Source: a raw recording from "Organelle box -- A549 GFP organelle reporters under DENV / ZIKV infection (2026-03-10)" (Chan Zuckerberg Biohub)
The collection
Live A549 human lung adenocarcinoma cells, each well carrying one GFP-tagged organelle marker (NPM1, H2BC21, ACTB, SLC3A2 or G3BP1), were imaged in 3D in two uninfected control wells, one Dengue-virus well and one Zika-virus well. It allows organelles and cell shape to be compared across these conditions over time. The record does not state a more specific aim.

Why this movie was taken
It is one field of uninfected control well A2, with the H2BC21 marker; no virus was added. Left panel: GFP-tagged H2BC21, marking chromatin, shown as the archive's maximum projection, which may not span the cells' whole depth; gamma 0.7, and the brightest parts can saturate. Right panel: the same field in label-free phase, reconstructed from brightfield, one plane only. Scale 0.353 µm per pixel. Four frames, at 0, 6, 12 and 18 h after the first frame; filming of the experiment began a few hours after virus was added to the infected wells. Cells can move, divide or detach unseen between frames. No correction for bleaching, drift or focus was added. The field was not chosen for what it shows and may be uneventful.

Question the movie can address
In uninfected cells, what happens, if anything, to the number, position, shape and chromatin appearance of nuclei, and to cell outlines in phase, over 18 h?

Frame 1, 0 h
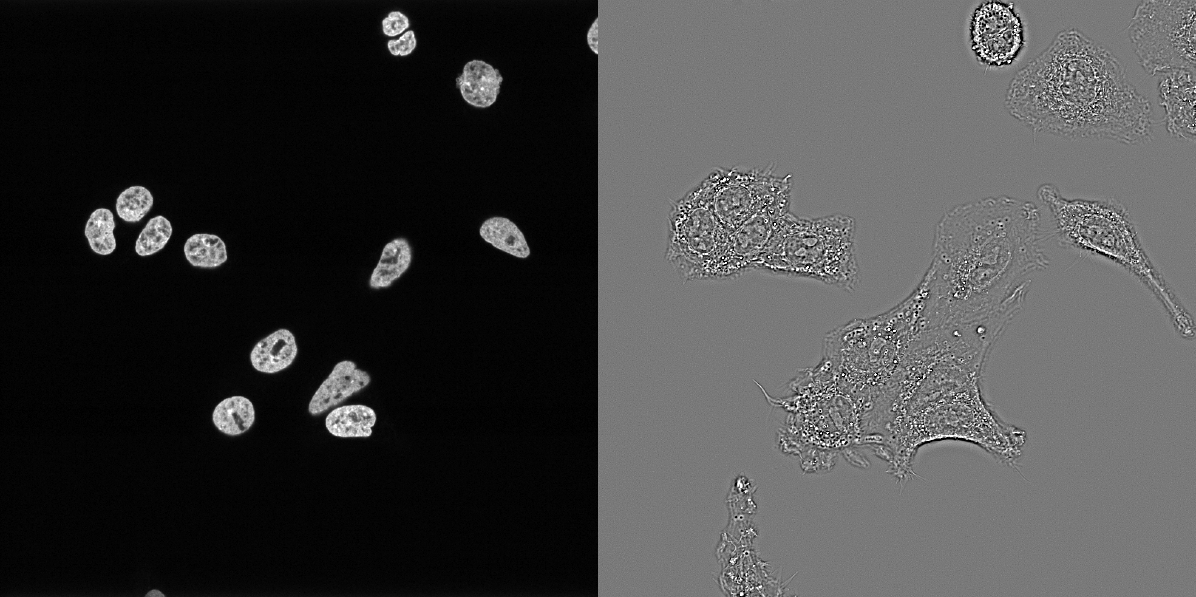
These A549 cells, an epithelial line from a lung adenocarcinoma, carry GFP on the core histone H2B (H2BC21). Built into nucleosomes, it reports where chromatin lies and how densely it is packed. Phase adds the cell bodies, whose adhesions and actomyosin set shape and movement. No virus was added, so this well gives the baseline of division, migration and nuclear change against which infected wells can be read.

Most cells are in interphase: thirteen nuclei lie wholly in the field, with slivers of two more at its edges, and none shows a metaphase plate or separating chromosome sets. Chromatin forms a fine mesh with brighter, denser foci, around dark gaps that are probably mainly nucleoli, which contain little DNA. Several nuclei are notched or lobed, common in this aneuploid cancer line.

The culture is sparse. Four cells form a tight island, others make a looser, spread group whose concave free edge suggests tension between adhesions, and a lone spindle-shaped cell draws out a long tail, as migrating cells do. At the top, one rounded, refractile outline encloses two abutting nuclei, each only about half the area of the other nuclei, with a thin line between them in phase. The line looks like a cell boundary, so these are probably two tightly pressed cells, perhaps recent daughters; one binucleate cell remains possible.

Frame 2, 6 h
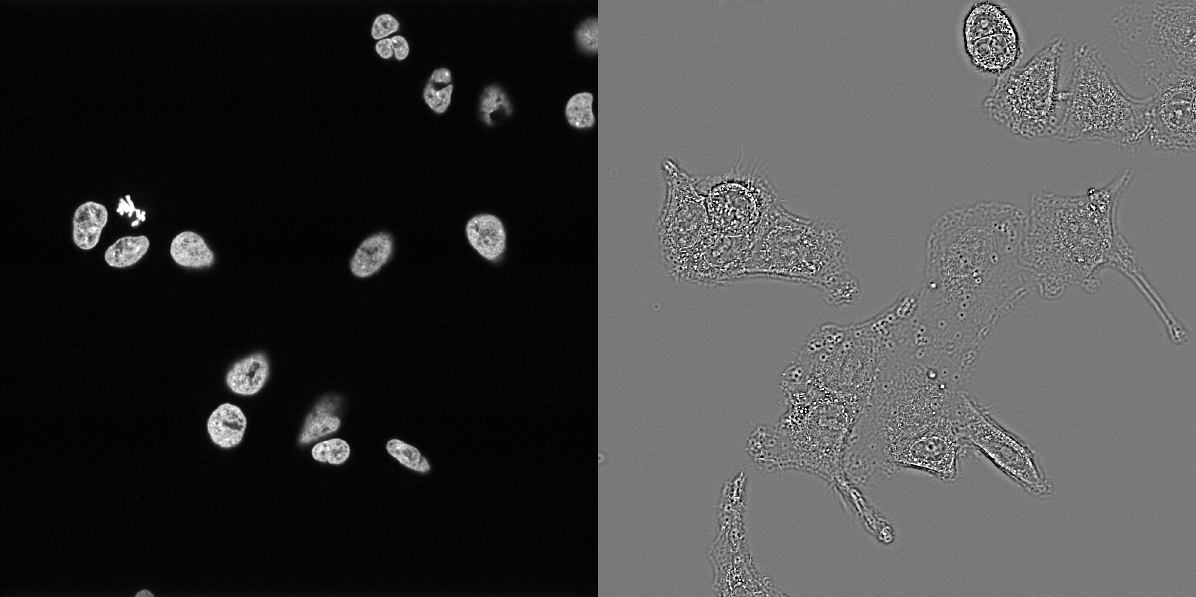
The uninfected cells are cycling. In the tight island, one cell has rounded up and its chromatin has condensed into very bright, separate clumps. That fits prometaphase, when spindle microtubules are still gathering chromosomes; with no plate formed, delayed or faulty alignment is also possible.

Two other divisions were probably completed between frames. Near the top, two cells with smaller nuclei occupy the site of one large cell, and a thin link between their facing edges may be a midbody remnant. In the lower group, the notched nucleus (about 190 µm²) has given way to two of about 110 µm², one near its place and one in a new elongated cell some 27 µm away. Together they carry about the same H2B signal as the notched nucleus did, which favours division over immigration. The broad concave edge, which bounded that cell, has shrunk to a short one, as expected if its owner rounded up, divided and re-spread.

The spindle-shaped cell has spread toward a neighbour, its nucleus rounder, while keeping its tail. A further nucleus has entered at the field's edge. The refractile outline now holds three chromatin lobes, one on one side of a clear dividing line and two on the other. That fits two tightly pressed cells, one with a deeply lobed or double nucleus. Softer nuclear edges elsewhere may be focus.

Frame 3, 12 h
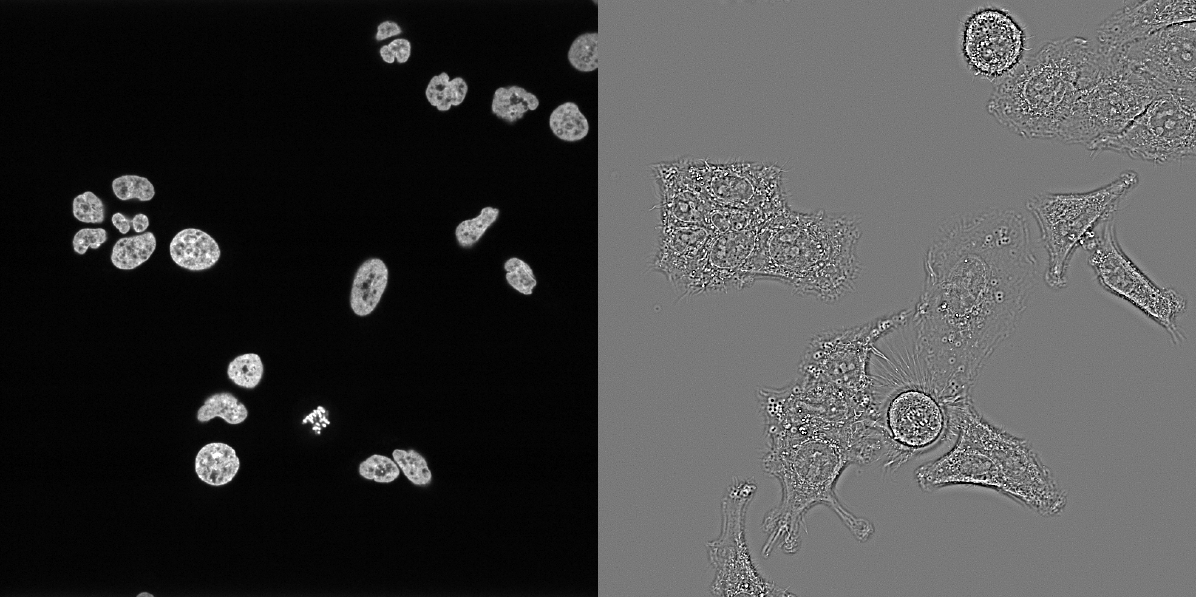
The uninfected population keeps dividing, but not always cleanly. In the island, the mitotic cell has re-spread and no condensed chromosomes remain. Its former site now holds a single notched nucleus of about 120 µm² and two very small, rounded ones of about 40 µm² each. The small pair together carry roughly three quarters as much H2B signal as the larger nucleus, too much for one or two stray chromosomes. The likeliest reading is that one daughter's chromosomes were enclosed in two nuclei, as after scattered alignment or a multipolar spindle. Beside them, two smaller nuclei, one lobed, replace one, probably after a second division.

The spindle-shaped cell also probably divided, since two touching elongated cells with smaller nuclei occupy its place. In the lower group, a cell has rounded up and its condensed chromosomes form separate bars around a gap. This fits a prometaphase rosette, the typical early arrangement in human cells [PMC5832872], though a plate seen end-on cannot be excluded. Fine fibres radiating from it are probably retraction fibres, which keep rounded cells anchored. An extra nucleus nearby probably comes from division, since bare ground surrounds the group.

The two cells near the top are spread and touching, their nuclei now strongly lobed. The nuclei of the large flat cell and one island cell have enlarged, the latter by about a third in 6 h with more H2B signal, consistent with interphase growth and DNA replication, though focus may contribute. The refractile outline persists, slightly larger, with three chromatin lobes.

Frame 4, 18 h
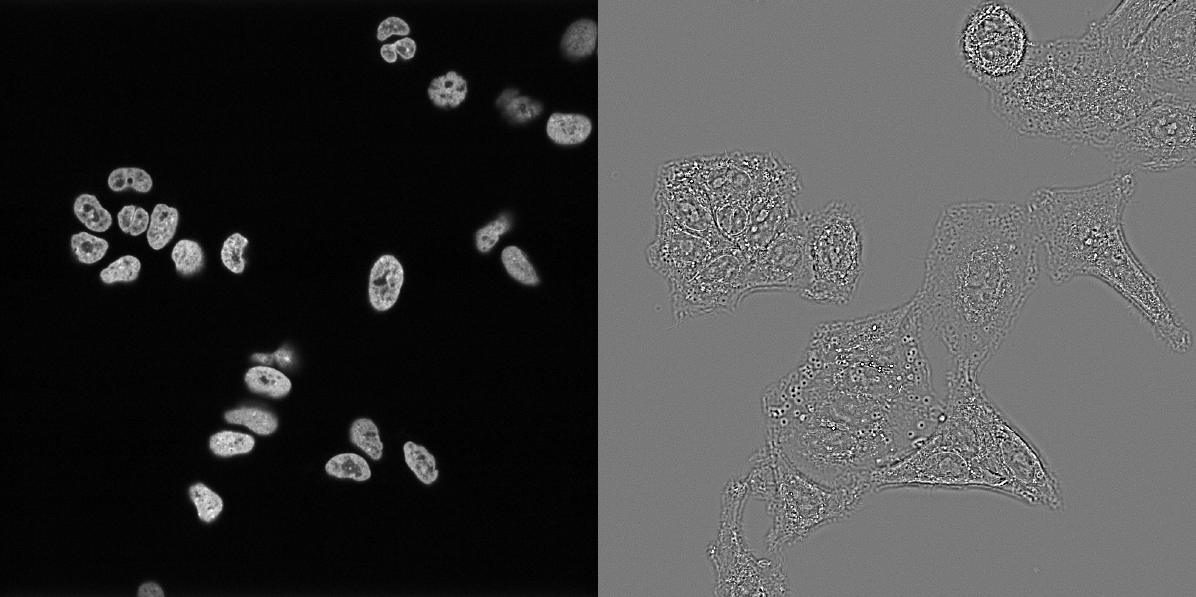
The uninfected population has kept proliferating, and no condensed chromosomes remain. In the island, two large nuclei have been replaced by four smaller ones, so both cells probably divided between frames. With the two earlier divisions, all four founders have probably divided once in 18 h. At the island's edge, one cell's thick, dark rim suggests a daughter still re-spreading.

The two very small nuclei have enlarged by roughly a quarter and lie pressed together, probably in one binucleate daughter, though one deeply cleft nucleus is possible. Their combined H2B signal now equals that of the notched nucleus beside them, which supports a roughly even share of chromatin packaged into two pieces. Their growth fits nuclei that are importing protein. The notched nucleus has become bilobed, with a small, sharp hole at its waist.

In the lower group, the rounded cell has re-spread and its fibres are gone. Eight chromatin bodies replace six, fitting completion of this mitosis and probably one more division, though lineages are uncertain. One blurred, two-lobed body could be a misshapen nucleus, a dying cell or one out of focus. The spread cells have formed new contacts below.

The refractile outline remains round and multilobed within, but it has enlarged and its rim is less dark, so its contents may be flattening slowly.

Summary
H2BC21, built into nucleosomes, follows chromatin as these uninfected cells cycle. They grow while spread, round up and condense their chromosomes, then divide and re-spread, with adhesions and actomyosin setting their shape. At 0 h every nucleus looked interphase. At 6 h one island cell was in an early, unaligned mitosis. By 12 h a single notched nucleus and two very small ones occupied its site, suggesting that one daughter's chromosomes were enclosed in two pieces, and a second cell had rounded up, anchored by probable retraction fibres. By 18 h both mitoses were over. The four-cell island had become about eight cells, one apparently binucleate, and remained cohesive. Outside it, cells changed shape, and the spindle-shaped migrant gave way to two nuclei. The large flat cell kept a single nucleus throughout, which became larger, while the refractile outline stayed round, enlarging slightly around three chromatin lobes. Anaphase and cytokinesis fell between frames, so most divisions are inferred from nuclear number, size and position.

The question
The movie answers this partly. Nuclear bodies wholly in the field rose from 13 at 0 h to about 26 at 18 h; this overstates proliferation, since some cells hold several, and at least one nucleus entered at the edge. Division is best supported in the island, at 6, 12 and 18 h, and where one nucleus gave way to two smaller ones with a similar total H2B signal. Nuclei moved modestly, and several became lobed or smaller after probable divisions. Chromatin condensed strongly in one cell each at 6 and 12 h; elsewhere it kept its interphase mesh, with blurred nuclei limiting texture comparison. Outlines rounded, re-spread, elongated and formed new contacts. Six-hour gaps leave lineages and mitotic duration unresolved.

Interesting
First, the suspected faulty mitosis left two small nuclei that persisted and enlarged by 18 h, while the other probable product became bilobed with a small hole. The two sides carried nearly equal H2B signal at 18 h, so the fault probably lay in how chromatin was gathered into nuclei more than in how much each daughter received; gain or loss of a few chromosomes would not show. The hole is darker than larger nucleoli nearby, which favours a ring-shaped nucleus over a nucleolus. Both sisters being misshapen hints at a shared mitotic fault. One known route, after Aurora A inhibition, bends chromosome sets around the spindle poles and misshapes nuclei [PMC12669695]; nothing here reports its cause. Imaging every few minutes with tubulin, centromere and lamin labels would test this.

Second, the migrant's two daughters looked separate at 12 h, but at 18 h one outline seems to enclose both nuclei. The sisters may simply overlap, or the cytokinetic bridge may have regressed, leaving a binucleate cell. My confidence is low; a membrane marker and frequent imaging would decide.

Third, the refractile outline contained a dividing line at 0 and 6 h, with one nucleus on one side and a nucleus that became two lobes on the other. Two cells pressed tightly together, poorly spread, are therefore likelier than one multinucleate cell, though the line is less clear at later times. Why they spread so slowly is unknown. Membrane, viability and adhesion staining, with 3D imaging, could separate these.

